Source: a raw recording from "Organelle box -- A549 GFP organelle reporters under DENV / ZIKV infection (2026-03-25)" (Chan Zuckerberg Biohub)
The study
Live A549 human lung adenocarcinoma cells, each well carrying one GFP-tagged organelle marker, were imaged in 3D every 6 h on a spinning-disk confocal in two uninfected wells, one Dengue-infected and one Zika-infected well per marker. Phase was reconstructed from brightfield.

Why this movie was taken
It is one uninfected control field, from well B2, in a collection for comparing organelles and cell state with and without virus; it was not chosen for any event. Left panel: GFP-tagged H2BC21, a chromatin marker, meant as a maximum projection, but GFP was not recorded in any of the four frames, so this panel is blank and says nothing about the cells. Right panel: label-free phase, one plane. Frames are at 0, 6, 12 and 18 h after the first frame; scale 0.353 µm per pixel. No virus was added to this well. Cells can move, divide or detach unseen between frames, and one plane misses structures above or below it. Drift and focus were not corrected. Fields of one well may overlap and are not independent replicates.

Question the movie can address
In phase alone, what do uninfected cells in this field do over 18 h in number, shape, position and contact with one another, as a baseline for the infected wells?

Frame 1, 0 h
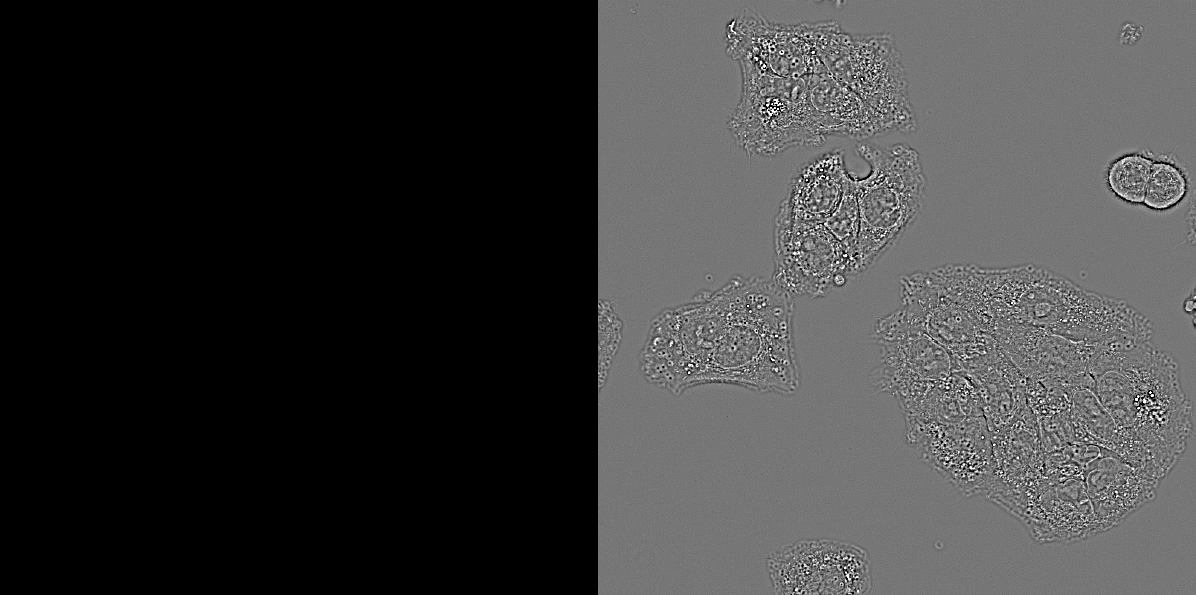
A549 cells are lung carcinoma cells that keep an epithelial habit: they flatten on the substrate, hold neighbours through cell-cell junctions, and push actin-rich lamellae into free space. With no virus here, their growth, division and movement set the baseline against which infected wells can be judged. The H2B chromatin reporter was not recorded, so nuclear and mitotic state must be read from phase alone.

The cells are now well spread and subconfluent, gathered in islands that suggest clonal growth or earlier aggregation: one of roughly a dozen or more cells, two smaller groups of about four, and a patch with two nuclei that could be two cells or one binucleate cell. It touches the middle group at a corner. Most visible nuclei are in interphase, with smooth outlines and nucleoli, surrounded by granules that probably include lipid droplets and endolysosomes. Thin, ruffled margins face open substrate, while smooth concave edges, as in the middle group's notch, suggest actomyosin tension between adhesions.

Apart from the islands, two equal, rounded cells press together, each about 16 µm across, with fine fibres reaching outward. They are probably daughters finishing division, although two cells rounding up for another reason cannot be excluded. If they are daughters, they should respread. A spread cell cut by the field edge lies close to them. A body bearing small spheres, also cut by the field edge beside the large island, may be a blebbing or damaged cell.

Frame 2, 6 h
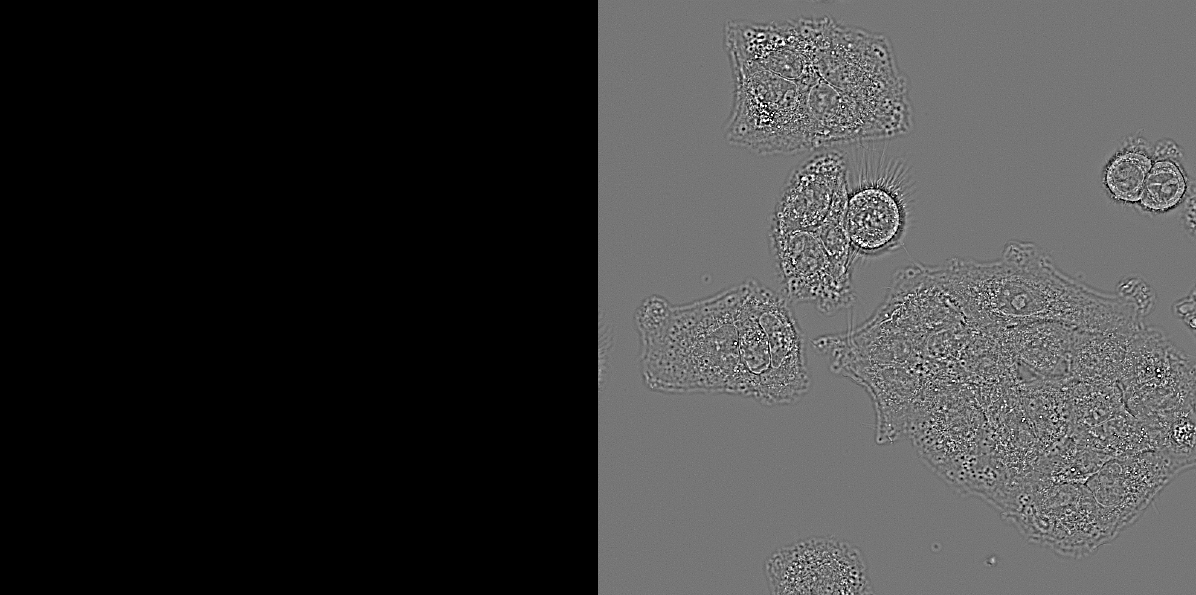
One cell of the middle group has rounded up, most likely to divide. At 0 h it was flat, with a clear nucleus beside the notch; now it is a sphere about 21 µm across, still against its neighbours, with no nuclear outline visible in this plane. Retraction fibres fan out over the ground it previously covered, as expected when adhesions disassemble and cortical tension rises; in other cells such fibres help orient the spindle and guide respreading (PMC7614879). No blebs point to apoptosis. No metaphase plate is visible, but phase can hide one: in other uninfected fields where H2B was recorded, similar rounded cells held condensed chromosomes. At the field edge beside the left patch, a spread cell has withdrawn from view and left a similar fan of fibres, so it may also be rounding.

The two-nucleus patch now shows a third nucleus: two narrow nuclei lie side by side across a border, probably daughters of an unseen division. The large island has spread outward, with pointed protrusions and taut concave edges, suggesting traction by its margin cells.

The isolated pair remains round with small ruffles, but each cell now shows an outlined nucleus, so both are probably in interphase rather than mitosis. They could be daughters that respread slowly, since daughters usually flatten within a few hours, or simply poorly adherent cells.

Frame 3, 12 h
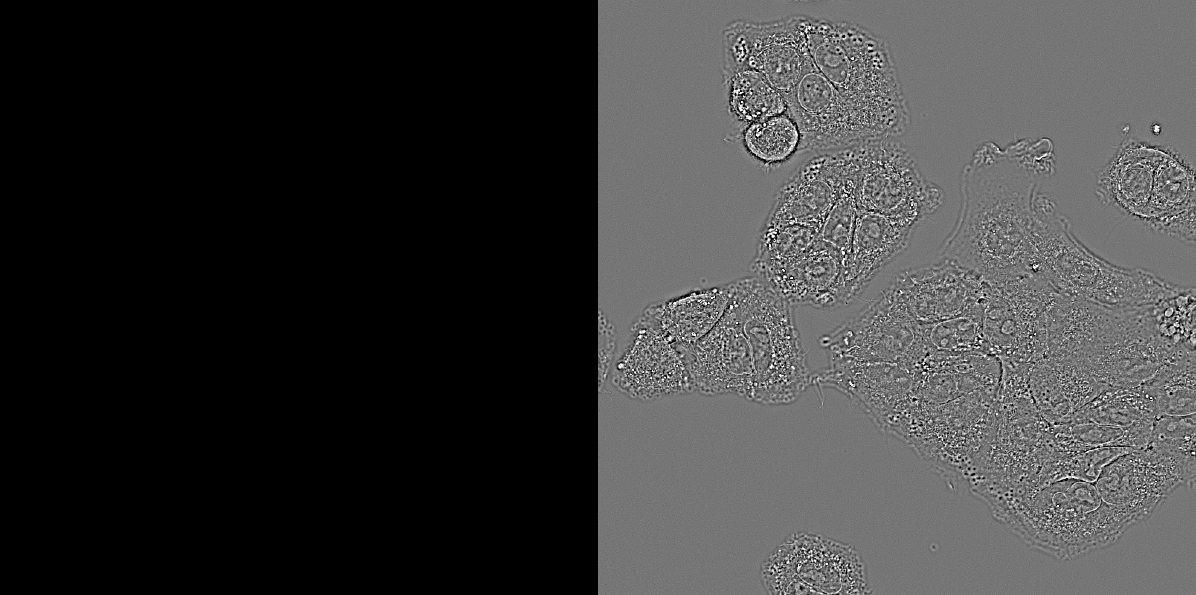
Division and spreading now proceed together: nuclei have been added to several islands while the islands keep taking new ground, with cells covering roughly half the field against about two fifths at 0 h. The middle group's sphere is gone, and two flat interphase cells with nucleoli now occupy its side, so the cell most likely divided and its daughters respread within 6 h. The group's opposite side also shows three nuclei where two lay, suggesting a second, unseen division.

In the upper group, the formerly flat, granule-rich lower-left cell is replaced by two abutting compact cells, one still round (about 18 µm) and one flatter. They are probably daughters regaining adhesion at different rates. The left group has two compact cells where one broad cell lay, suggesting another division. The cell withdrawn past the field edge at 6 h has spread back into view. The upper and middle groups' margins now meet.

At the large island, a margin cell's broad lamella reaches roughly 40 µm beyond the 6 h edge. A nucleus lies well outside that old margin, so the cell body has advanced too. The ruffled front suggests Arp2/3-driven actin assembly, and the concave sides suggest contractile tension. A pointed protrusion reaches the left group.

The isolated pair has partly spread and touches the field-edge cell, so slow-spreading daughters remain possible. The island has reached the sphere-bearing body at the field edge, now seen as a vesicle-filled cell that could be stressed or dying.

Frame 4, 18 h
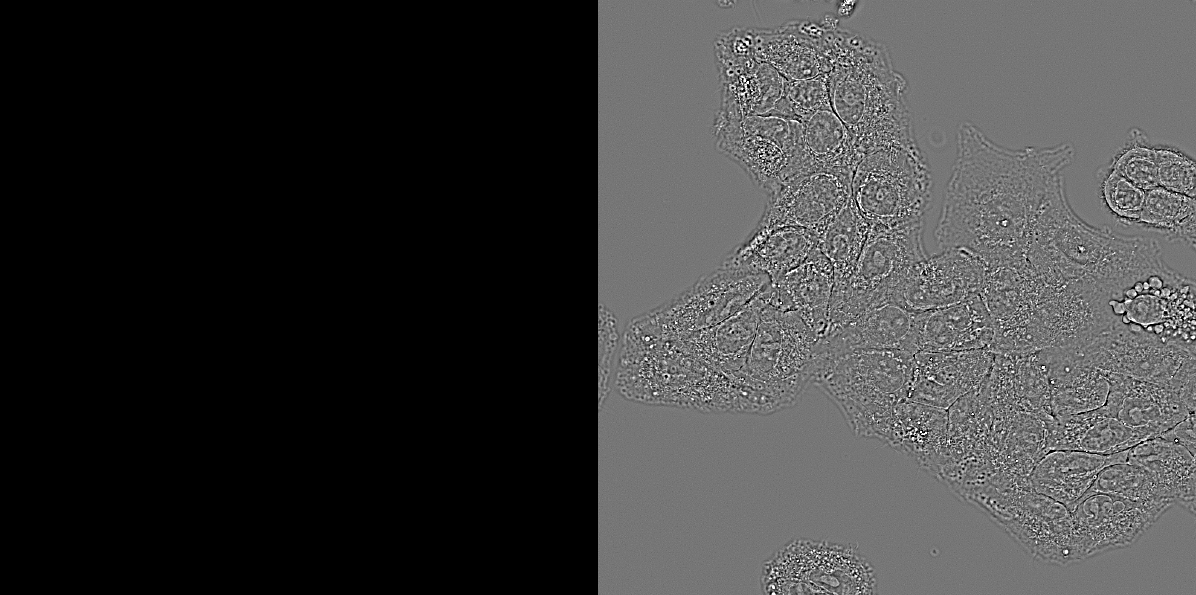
The main islands have joined into one epithelial sheet. The upper, middle and left groups and the large island now share cell borders, and most gaps between them are filled by spread cells; a cleft of open substrate remains beside the lamella. Margin lamellae probably met, stopped protruding and formed junctions, which in other epithelia are cadherin-based. A smooth concave margin now spans the upper to left groups, suggesting tension shared across the merged edge.

The upper group's round cell has flattened into the sheet. Granule patches like that of the original broad cell now lie in two neighbouring cells, supporting division followed by respreading. A further small nucleus in this group suggests another unseen division. The broad lamella has lost its ruffles and now ends in pointed corners joined by concave edges, so protrusion has probably given way to adhesion and contraction.

The isolated pair's place now holds four compact cells, each with a nucleus. Both may have divided, although cells could have entered from outside the field.

The vesicle-filled cell now shows a compact, smooth-edged body ringed by spheres up to about 4 µm, while its neighbours remain spread. It may be dying, but similar spheres were already present at 12 h, and a sphere-covered cell in another field of this well later flattened and kept a nucleus, so the spheres alone do not establish death.

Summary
A549 cells grow as adherent epithelial islands. They round up to divide, respread against their neighbours, and push lamellae over free substrate until islands meet. At 0 h the cells formed separate, subconfluent islands plus one isolated round pair. By 6 h a flat cell of the middle group had become a sphere about 21 µm across trailing retraction fibres, a cell at the field edge had withdrawn leaving similar fibres, and the large island had spread toward the left. By 12 h two flat interphase cells lay where the sphere had been, which probably means it divided, and the edge cell had spread back. The upper group had a compact new pair, and a ruffled lamella of the large island reached about 40 µm beyond its 6 h margin. The large island also touched the left group by a thin protrusion, and the upper and middle groups met. By 18 h upper, middle, left and large islands formed one sheet, with most gaps filled and newly shared borders. The lamella had lost its ruffles, and the isolated pair, partly spread at 12 h, had given way to four compact cells. A vesicle-filled cell seen at 12 h was ringed by spheres at 18 h, and its fate is uncertain.

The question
Partly answered. Uninfected cells increased in number: the middle group went from four nuclei to about six and the left patch from two to about four between 0 and 12 h, and the upper group from four to about six by 18 h. Cell cover rose from roughly 38% to 56% of the field, so spreading accompanied division. Divisions are inferred, since none was caught with visible chromosomes; other uninfected fields with H2B support reading such round cells as mitotic. Most cells stayed flat, with temporary rounding (6 and 12 h) followed by respreading. Islands mainly spread at their margins, and the contacts of the four main groups became continuous by 18 h, apart from a remaining cleft. The lower cell or pair, cut off by the field edge, barely moved. Six-hour gaps, cells crossing the field edge and one focal plane prevent exact counts, division rates or tracks. With no GFP, chromatin state is unavailable, and one field cannot define the well's variability.

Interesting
1. The isolated pair was round at both 0 and 6 h, although both cells had outlined nuclei at 6 h, then partly spread at 12 h, with four cells there at 18 h. Delayed adhesion followed by division is possible, but so is entry from the field edge, where another cell was already in contact at 12 h. Confidence is low to moderate. Imaging every 10 min with working H2B-GFP would distinguish these.

2. The sphere-ringed cell remained among spread neighbours, with no visible extrusion by 18 h. A sphere-bearing object stood at the nearby field edge at 0 and 6 h, so the advancing island may have reached an already damaged cell. Death is possible but not established: in another field of this well, a sphere-covered cell flattened over 18 h and kept a nucleus, though one with dim, unusual chromatin. A wider field with caspase-3/7 and membrane-permeability dyes would separate death from reversible blebbing or vacuolation.

3. The merged groups shared a smooth concave margin at 18 h. It may carry an actomyosin cable joining cells mechanically, as actin cables do at concave edges of kidney epithelial colonies (PMC10482382), though adhesion geometry alone could shape it. Confidence is low to moderate. Actin and phospho-myosin staining, recoil after laser cutting, and myosin inhibition would test it.

